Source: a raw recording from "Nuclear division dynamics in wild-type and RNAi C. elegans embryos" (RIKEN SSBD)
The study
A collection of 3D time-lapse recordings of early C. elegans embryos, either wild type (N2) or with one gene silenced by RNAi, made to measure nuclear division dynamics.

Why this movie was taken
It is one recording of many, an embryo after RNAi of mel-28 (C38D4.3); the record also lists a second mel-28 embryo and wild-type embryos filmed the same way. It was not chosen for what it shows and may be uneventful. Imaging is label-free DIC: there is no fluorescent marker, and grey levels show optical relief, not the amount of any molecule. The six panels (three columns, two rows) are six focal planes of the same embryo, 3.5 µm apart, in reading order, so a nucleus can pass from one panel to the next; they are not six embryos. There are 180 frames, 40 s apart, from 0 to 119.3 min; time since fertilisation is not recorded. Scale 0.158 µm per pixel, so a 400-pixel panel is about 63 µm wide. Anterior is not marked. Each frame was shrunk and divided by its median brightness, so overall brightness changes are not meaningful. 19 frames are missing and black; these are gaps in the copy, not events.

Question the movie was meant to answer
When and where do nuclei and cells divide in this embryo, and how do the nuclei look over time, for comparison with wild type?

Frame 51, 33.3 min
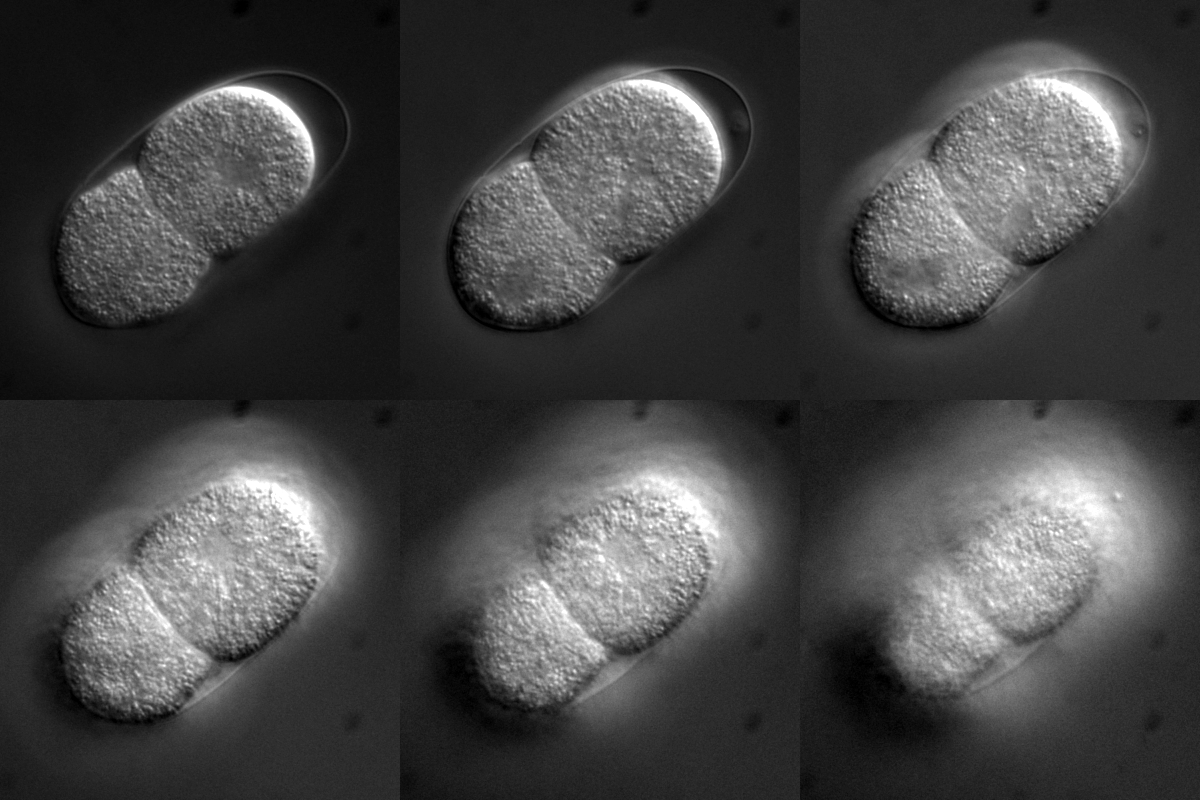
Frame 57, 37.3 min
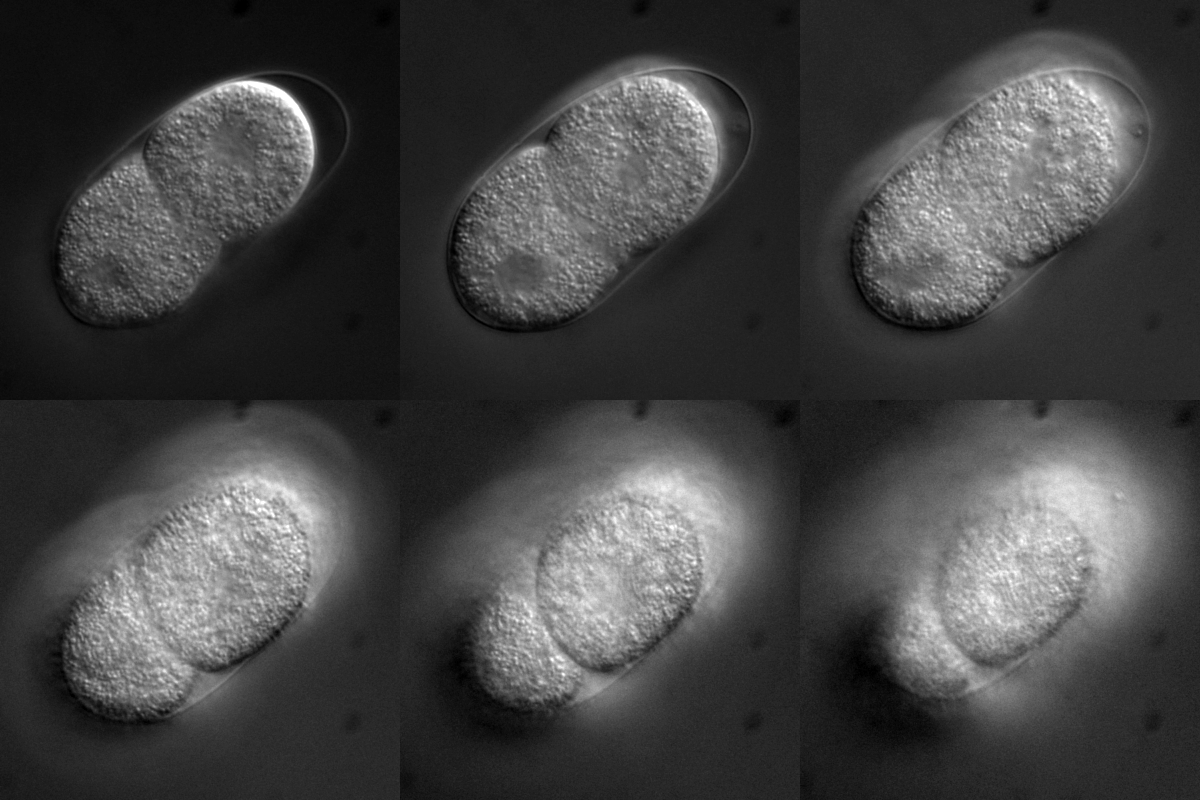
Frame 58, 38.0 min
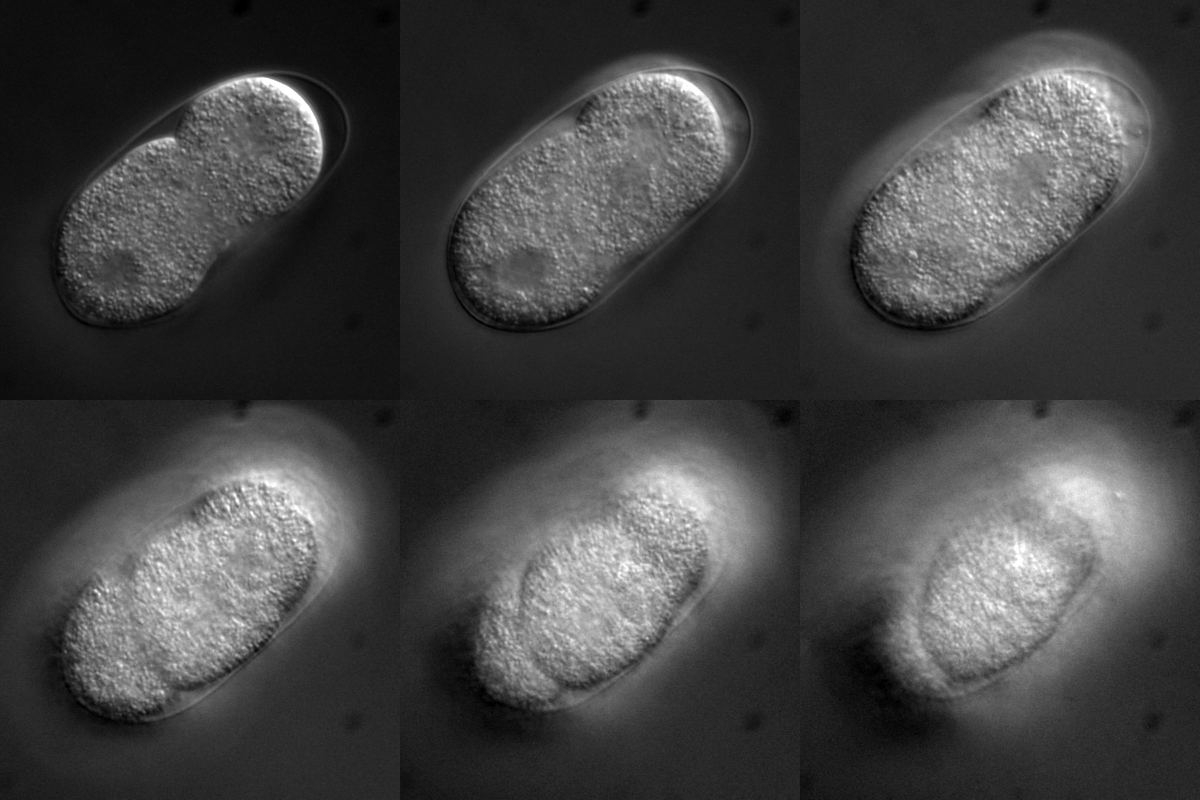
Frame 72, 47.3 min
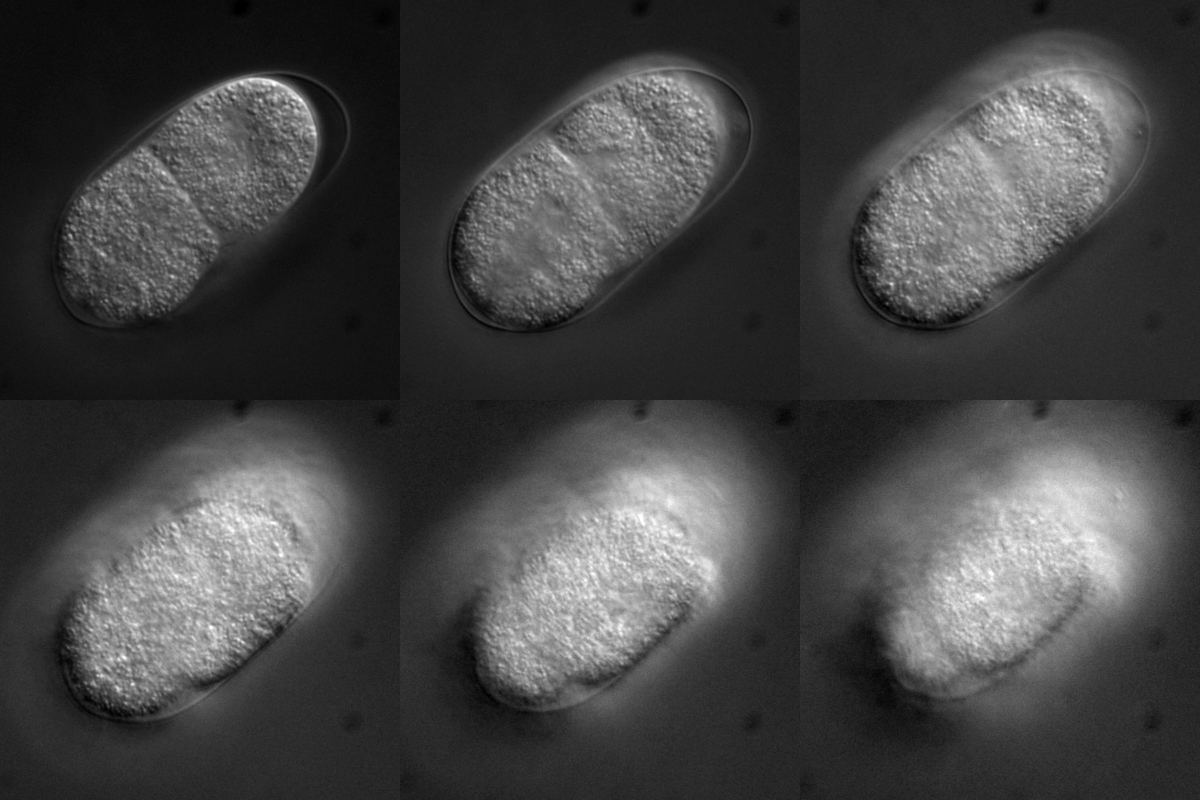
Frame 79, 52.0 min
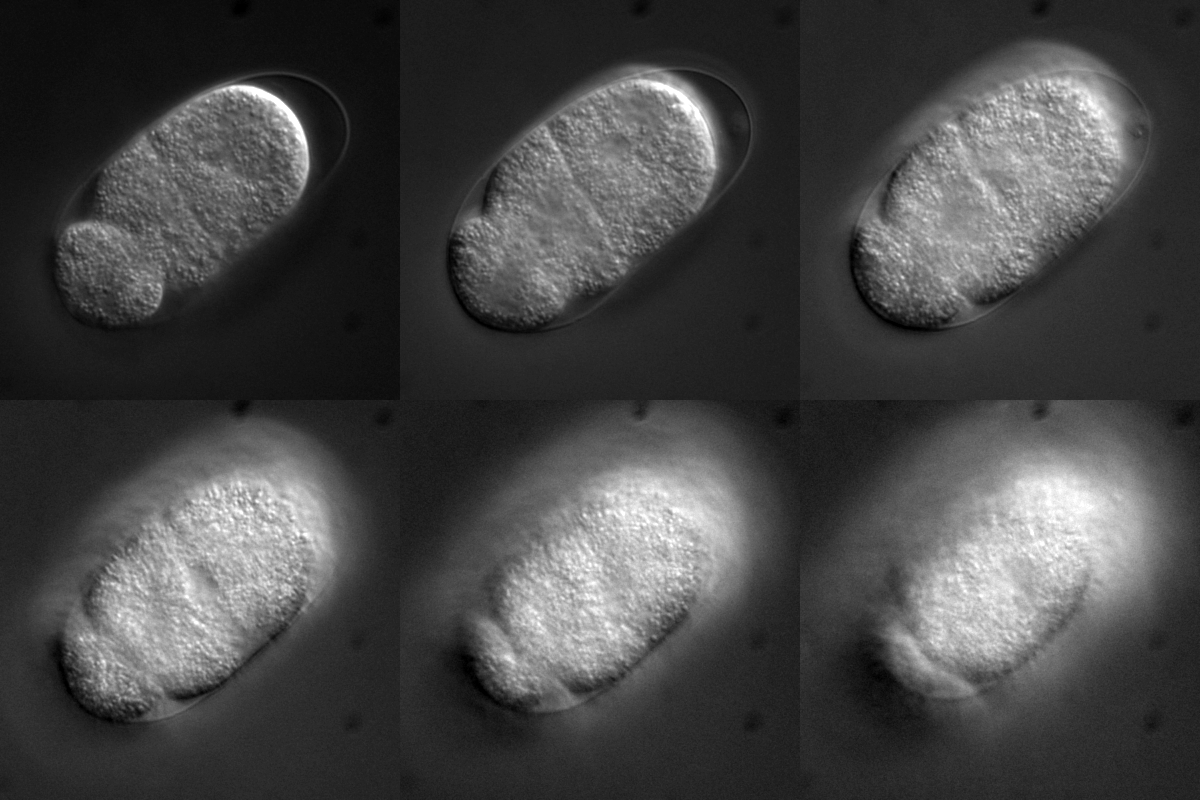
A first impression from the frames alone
P1 divides 11-13 min after AB, and most of the delay lies before P1's nucleus breaks down. Seen: AB furrows at about 38-39.3 min. P1 keeps a compact nuclear disc until about 45 min, then shows a diffuse streak along the long axis, and furrows only at about 50-52 min. Streak to furrow takes about 5 min, so most of the lag falls in interphase or prophase, not in a stalled spindle. Notes: a second depleted embryo lagged 7-8 min, against about 2 min in two wild-type embryos. Known: P1 is more sensitive than AB to ATL-1/CHK-1 replication checkpoint signalling, and a longer P1 lag has been reported after MEL-28 damage. Inference: the delay is in S phase or mitotic entry rather than at the spindle checkpoint. Slow import of mitotic regulators is an equal alternative.

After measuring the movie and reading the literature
Losing MEL-28 delays the germline-side cell's division
In both of two worm embryos depleted of the nuclear-pore protein MEL-28, the rear cell of the two-cell embryo divided about 7 to 13 minutes after its sister, against 1 to 3 minutes in four normal embryos; this delay was already published, and these images cannot settle which part of the cell cycle is slow.

The two-cell worm embryo divides in order: the larger anterior cell AB, then about two minutes later the germline-side cell P1. What cannot be settled comes first. The claim that most of the delay lies before P1's nucleus breaks down needs a chromosome or replication marker, and its cause needs checkpoint co-depletion; neither exists in these movies. A DIC substitute was run twice and gave an ambiguous answer.

The lag itself is solid in the animals counted. In the main mel-28(RNAi) embryo AB furrows at 38.0 min and P1 at 50.7-51.3 min, about 12-13 min apart. The second depleted embryo lags 6.7-8.7 min. Thus 2 of 2 depleted embryos are late, against 0 of 4 wild types, which lag 1.3-3.3 min. From P0 cytokinesis, AB is modestly slow in both (16-17 against 12-15 min), so P1 is not the only cell affected, but P1 is far slower (23-30 against 14-17 min). Two depleted embryos show direction, not a distribution.

In the main embryo P1 keeps a compact disc after AB begins to furrow. It softens at 40-42 min, a granule-poor zone remains to about 45 min, and granules return from 46 min. Breakdown at 46 min would put most of the excess before mitosis; breakdown at 40-41 min would put most of it in mitosis. Wild-type P1 shows its first score rise 1.3-3.3 min before furrowing, but can score low again during mitosis, so the measure does not distinguish a nucleus from a spindle. MEL-28 is needed to build the envelope, which makes the disc a poor marker in exactly this mutant. The second embryo shows no disc. I put late entry at about 55%.

Processing could not create the lag: every frame is kept, none is duplicated, shrinking and median division do not move times, and missing frames add one to three frames of uncertainty. The 3.5 µm plane spacing and missing frames could blur the moment the disc disappears.

The finding is already in print. A study of MEL-28 domains reports by DIC that P1 is much delayed in mel-28 embryos, 424 against 154 s for one truncation, reduced to 286 s by atl-1 RNAi, and a 1513 s P1 cycle in another mutant. The authors note that rescue is partial and other checkpoints may act. Stronger replication-checkpoint and spindle-checkpoint responses in P1 are also known. What remains is a larger lag in one RNAi embryo and slight AB slowing. The dataset record reports no timing.

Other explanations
1. Spindle-checkpoint delay, stronger in P1. SEEN for: disc change at f61-62; even the later candidate leaves 4.7-5.3 min to the furrow against 1.3-3.3 min in wild type. PUBLISHED for: stronger checkpoint in P1 (PMC13104992); failed congression in a MEL-28 mutant and only partial atl-1 rescue (PMC4920428). Against: granule-poor round zone persists to f69, though a spindle can also be granule-poor. Main cause 30%; contributor 55%. Untested.
2. Slow import of mitotic regulators. PUBLISHED for: reduced P1 nuclear growth in a MEL-28 truncation (PMC4920428). Against: must act more on P1 than AB. Contributor about 40%. Untested; DIC cannot separate it from explanation 1 of the first reader.
3. General slowing (temperature or health). For: AB interval is longer in 2 of 2 mel-28 embryos by about 0.7-5 min. Against: P0-to-P1 is stretched far more (6-16 min). As sole cause about 5%.
4. Missing frames, focal plane, or processing. Gaps near the events are 1-2 frames and are already inside the brackets; furrows were checked in several planes. Under 2% for the lag. For the phase reading, focal drift of the disc between 3.5 µm planes could produce the transient change at f61-63: about 25%.

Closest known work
PMC4920428 (opened), nearest. It says two-cell mel-28 embryos show P1 division much delayed relative to AB. Table 2, by DIC, cytokinesis onset to onset: P1 delay 154.1 s in controls (n=15), 423.5 s in mel-28 with MEL-28(1-1629) (n=10), 285.7 s with atl-1 RNAi (n=15); the Fig 6D caption says it shows this asynchrony. Loop2 mutant: P1 cycle about 1513 s against 1075 s (Fig 3C caption). Same: gene, cells, measure, direction, proposed checkpoint. Differs: mutant proteins, not RNAi; AB not lengthened (775.8 against 828.6 s); lag here 400-520 s and 720-800 s. Left as new: only a larger lag in one RNAi embryo and a modest AB slowing.
PMC2660272 (opened): depleting replication factors delays P1 especially, via ATL-1/CHK-1; S and M phases separated by nuclear envelope breakdown. Other genes.
PMC13104992 (opened): stronger P1 spindle checkpoint, needing nucleoporin NPP-21. Other gene; supports rival 1.
PMC3290650 (tried): not available.

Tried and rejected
Fixed-region granularity score: usable up to wild-type breakdown, then contaminated as neighbouring cells enter the region. Repeated with a tracked patch at two scales: reproduces both changes in main, still ambiguous, because low granularity also occurs in wild-type P1 after the first rise. Radial edge sharpness was too noisy to time anything. Neither score resolves a disc in the second mel-28 embryo. Timing AB breakdown in main was abandoned: no crisp disc. Blinded or automated furrow timing was not done.

